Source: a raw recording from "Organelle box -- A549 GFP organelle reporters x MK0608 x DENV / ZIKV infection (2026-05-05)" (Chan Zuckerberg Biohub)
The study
Live A549 human lung adenocarcinoma cells carrying one GFP organelle marker and one mCherry virus reporter are imaged in 3D every 6 h, with or without dengue or Zika virus, and with the replication inhibitor MK-0608 or its solvent DMSO.

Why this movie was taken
It is one of 10 fields of well G4 (Zika virus, DMSO) in a collection comparing organelles across infection and drug conditions. With this marker there are also uninfected wells with DMSO (G2) or 30 µM MK-0608 (G3). Top left: GFP-G3BP1, a marker for stress granules (maximum projection, possibly not the whole cell depth). Top right: label-free phase, one plane. Bottom left: mCherry pAL17, a Zika translocation sensor; from general knowledge, not the record, such sensors are anchored in the endoplasmic reticulum and are designed to enter the nucleus when cut by the viral protease. Bottom right: merge, GFP green, mCherry magenta. 0.353 µm per pixel. Four frames, 0, 6, 12 and 18 h after the first; filming began a few hours after virus was added (exact delay and dose not given). Cells may move, divide or detach unseen between frames. Fluorescence is at gamma 0.7 with fixed contrast and may saturate; no bleaching, drift or focus correction.

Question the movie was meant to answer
Do the distributions of G3BP1 and the virus sensor, and the look of the cells, change over 18 h in the virus-treated well, and if so, when and in which cells?

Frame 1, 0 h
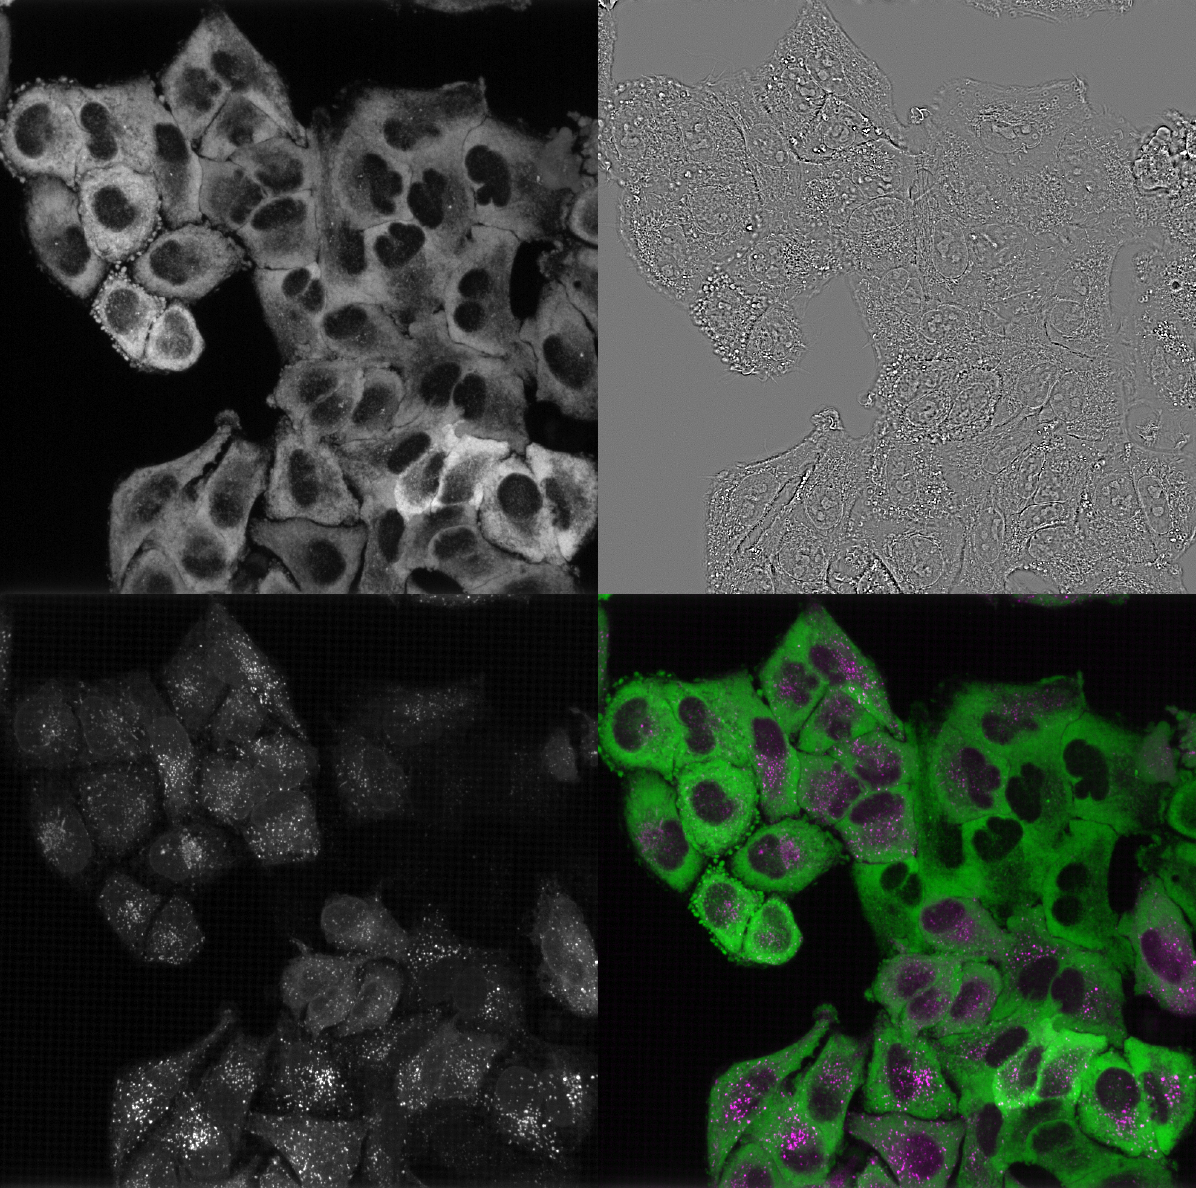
These A549 cells form an epithelial-like sheet in which two reporters follow a possible Zika infection. G3BP1 is a cytoplasmic RNA-binding protein. In stressed cells generally, when translation initiation stalls, it condenses with the released mRNAs into stress granules. Zika replicates on ER membranes, and in other studies it often blunts this response and G3BP1 gathers at viral double-stranded RNA [PMC6613768]. The sensor should stay at the ER until viral protease cuts it and mCherry enters the nucleus. DMSO leaves replication unblocked, so the test is whether either protein relocates, and in which cells.

For now the cells look mostly unstressed. G3BP1 fills the cytoplasm smoothly and is kept out of the nuclei, with only scattered tiny specks rather than clear stress granules. Sensor levels vary widely, and several cells in the middle of the sheet have almost none, so they could not report infection. Expressing cells hold it in bright perinuclear puncta over a dim haze, perhaps because mCherry survives in lysosomes; uninfected wells show the same puncta. A few nuclei slightly exceed their cytoplasm, one near the middle about 1.4-fold, but uninfected wells contain similar nuclei, so no cell shows convincing cleavage. Cells along one free edge carry G3BP1-filled beads resembling membrane blebs, a sign of local surface stress or retraction that also occurs without virus. Many nuclei are lobed or paired, again as in uninfected cells.

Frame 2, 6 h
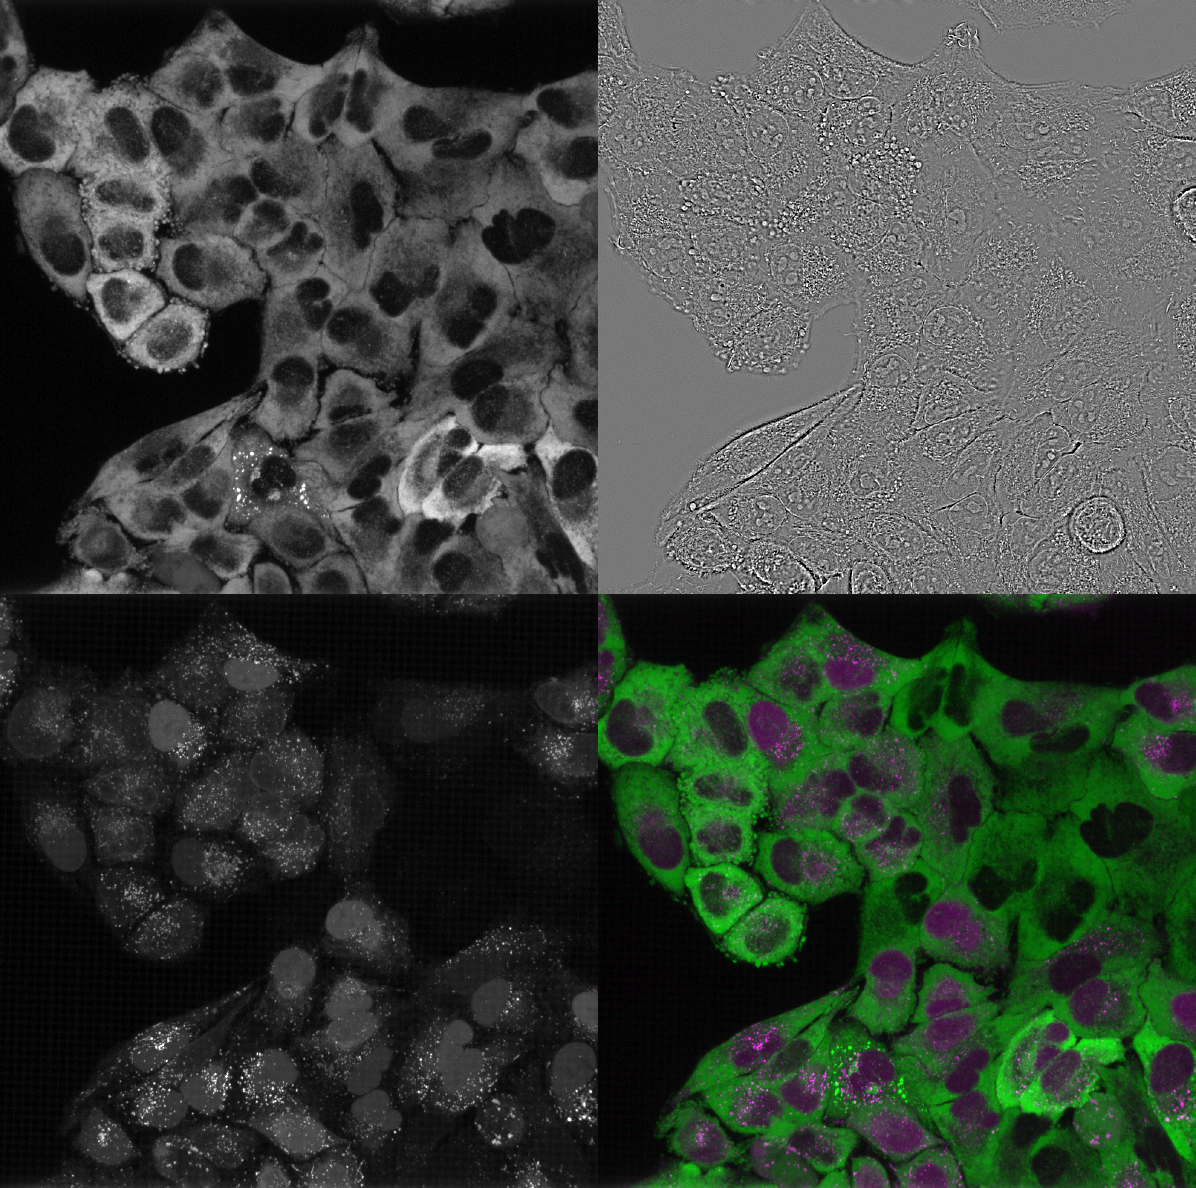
Zika protease has probably become active in many cells. Smooth mCherry now fills nuclei above their surrounding cytoplasm, most commonly in the lower half of the sheet and in a few cells above, as expected if cleavage frees the sensor from the ER. About a third of the measurable sensor-expressing nuclei (12 of 34) are now clearly enriched, more than in the uninfected fields examined (1 to 6 of about 34). The central cell that was only marginal at 0 h has become strongly nuclear. Other expressing cells, including the blebbing cells at the free edge, still lack clear nuclear enrichment, so infection appears asynchronous. Perinuclear puncta persist beside filled nuclei, so they probably hold a separate, perhaps lysosomal, pool.

Only one cell has condensed G3BP1 into bright cytoplasmic granules, with its diffuse pool depleted. Its nucleus also contains sensor, linking the stress response to probable infection, but its sensor-positive neighbours keep G3BP1 smooth. That fits Zika's known suppression of stress granules, or granules too brief for 6 h sampling. A rounded lower cell with no G3BP1-excluding nucleus is probably in mitosis, and one beaded free-edge cell has apparently been replaced by two smaller ones, a likely division.

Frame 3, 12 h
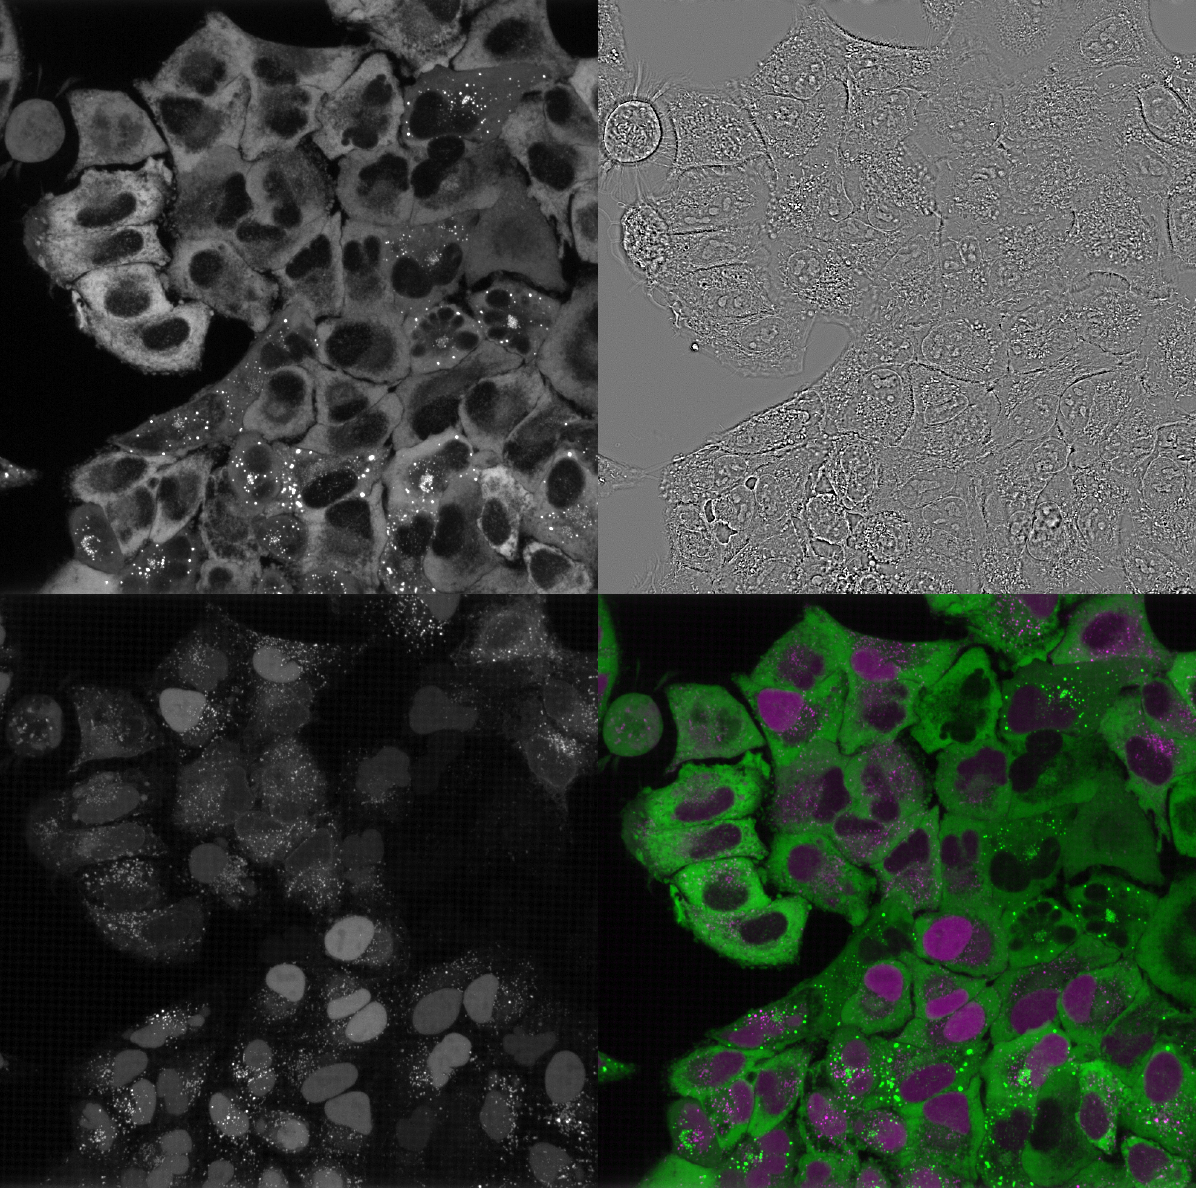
G3BP1 condensation has spread from one cell to roughly fifteen, mostly in the lower sheet but also in several central and upper cells, so translation is probably stalling in more cells. Uninfected wells form no such granules over the same period. Many granule-bearing cells have a dimmer diffuse G3BP1 pool, as expected if existing protein is moving into granules. The first granule cell appears to be still positive, so its granules have either lasted or re-formed. In several cells, granules also cluster beside the nucleus, perhaps near Zika replication membranes, though no viral marker tests this.

Protease activity has probably continued, because sensor is enriched in most measurable nuclei (25 of 32) and is brighter in many lower cells. Yet the brightest nuclei often sit in smooth G3BP1. Three central granule cells have too little sensor to report cleavage, whereas a dim upper one does show it in the nucleus. Infection may therefore trigger granules only at certain stages, with suppression incomplete. In several strongly nuclear central cells, the nucleus is flattened or indented against a round juxtanuclear zone that is poor in G3BP1 at its rim. This resembles the ring-shaped Zika replication compartment described elsewhere [PMC8699624], which is a plausible but untested identity.

The free-edge cells have lost most blebs and spread without granules or strong nuclear sensor, so this episode of blebbing was reversible. A rounded upper-left cell without a visible nucleus is probably in mitosis.

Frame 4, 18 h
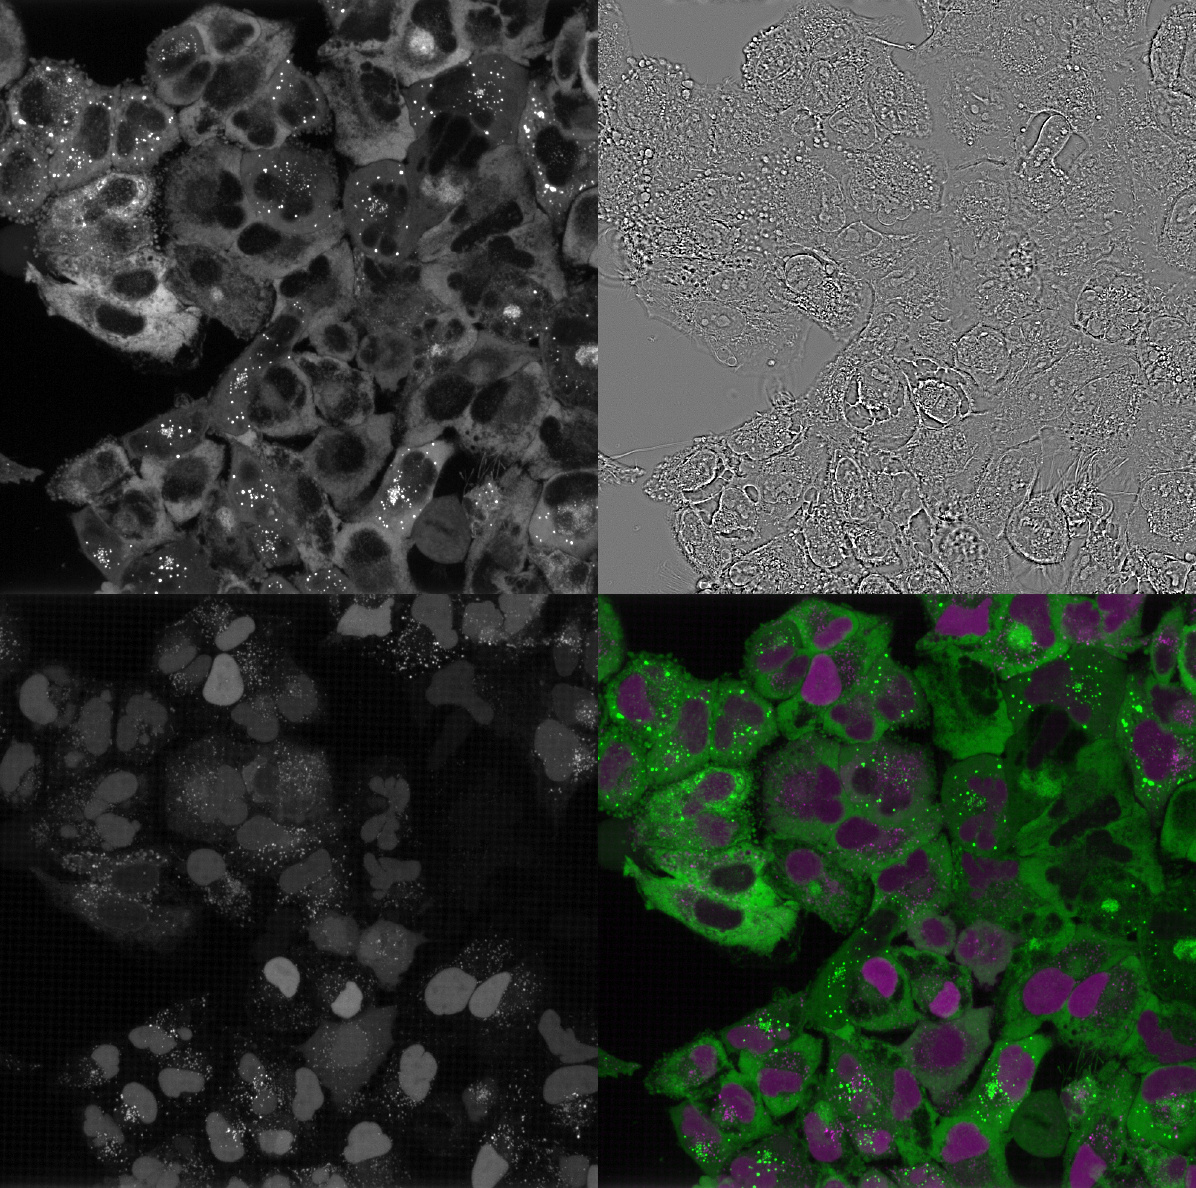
Sensor cleavage has probably spread to cells that lagged: the upper two free-edge cells and the upper-left group now hold mCherry in their nuclei, while the lower two free-edge cells still do not. About three quarters of measurable nuclei (28 of 36) are enriched, against about a tenth in uninfected wells. This supports asynchronous infection, although several upper-left cells may have migrated in or divided, since a probable mitotic cell stood there at 12 h.

G3BP1 granules appear in that upper-left group and in more central cells, and persist in many lower cells, about twenty in all, suggesting prolonged or repeated translational stress. Many cells with strong nuclear sensor still have smooth G3BP1, so cleavage and condensation remain poorly coupled. Several cells now concentrate G3BP1 in a compact cloud beside the nucleus with few peripheral granules. Granules may be merging there, or G3BP1 may be gathering around viral RNA.

In three central cells mCherry also fills the cytoplasm. Two are small neighbours where one brightly nuclear cell stood at 12 h, so they may be daughters that mixed the sensor at nuclear breakdown; impaired import or nuclear leakage is possible too. A rounded lower cell with a bar-shaped G3BP1 gap is probably in metaphase.

Cells now look more disturbed. Blebs have returned on the upper free-edge pair and its neighbours, several central and lower cells have sharper, rounder outlines with patchy cytoplasm, and one lower cell has shrunk onto retraction fibres beside a new gap. The sheet remains largely attached, without widespread death.

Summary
Zika replicates on ER membranes, and the sensor should release mCherry into the nucleus when viral protease cuts it. G3BP1 condenses with mRNAs when translation initiation stalls, a response that Zika often blunts in other studies. At 0 h, G3BP1 was smooth and no cell showed cleavage beyond what uninfected wells show. By 6 h, mCherry filled about a third of measurable nuclei, mainly in the lower sheet, while only one cell had bright G3BP1 granules. By 12 h, most sensor-expressing nuclei were enriched and roughly fifteen cells held granules, many with a dimmer diffuse G3BP1 pool, consistent with condensation of existing protein; some nuclei were indented by a round juxtanuclear zone. By 18 h, about three quarters of measurable nuclei held mCherry, including upper-left cells that had lagged or migrated in, and granules had appeared there too. Several cells concentrated G3BP1 beside the nucleus. Protease activity thus probably rose asynchronously, with stress usually following at population level but not tightly coupled cell by cell. The sheet stayed largely attached, though some cells rounded, blebbed or shrank by 18 h.

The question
Largely answered. Both distributions change: clearly nuclear sensor rises from 3 of 39 measurable nuclei at 0 h to 12 of 34, 25 of 32 and 28 of 36 at 6, 12 and 18 h, first in the lower sheet and a few upper cells. G3BP1 granules appear in one cell at 6 h, roughly fifteen at 12 h and about twenty at 18 h. Two other fields of this well change the same way, while three uninfected fields (two DMSO, one MK-0608) show neither trend, so both changes go with the virus and not with imaging or culture time. Many cells with strong nuclear sensor keep smooth G3BP1, and some granule cells have too little sensor to report cleavage. Cell appearance changes less: free-edge blebs are largely lost at 12 h but return at 18 h, and uninfected cells bleb too; rounder outlines, patchy cytoplasm and one shrunken cell appear late, without widespread death. Each condition is one well, no infected MK-0608 well was available to test dependence on replication, and 6 h gaps blur timing and cell identity.

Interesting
1. G3BP1 gathers into compact juxtanuclear clouds in several cells at 18 h, some of them with little sensor. These could be viral RNA sites, since G3BP1 colocalizes with double-stranded RNA in Zika-infected cells [PMC6613768], or merged granules or aggresome-like deposits. The pattern is clear, but its meaning is uncertain. Staining for double-stranded RNA, NS3, eIF3 and vimentin, plus cycloheximide, which dissolves typical stress granules, would separate these.

2. Several strongly sensor-positive central nuclei are flattened or indented against a round juxtanuclear zone, already at 12 h and still at 18 h. Its G3BP1-poor rim and faint core resemble the ring-shaped Zika replication compartment [PMC8699624]; ER-derived vacuoles, also reported for Zika [PMC6971992], are an alternative. Uninfected nuclei are often lobed, but I saw no such rings there at 18 h. I am fairly sure of the shape and less sure of its cause. Faster 3D imaging with ER and lamin markers, with and without MK-0608 in infected cells, would test it.

3. The brightest free-edge cells, the lower pair, stay free of granules, as do bright cells in uninfected wells, while dimmer infected-looking cells form them. G3BP1 overexpression alone is therefore unlikely to explain granules. The lower pair also shows no cleavage, so it may simply be uninfected. Tracking each cell's G3BP1 level before condensation, alongside phospho-eIF2α and puromycin labelling, would test whether translational arrest predicts granules better.

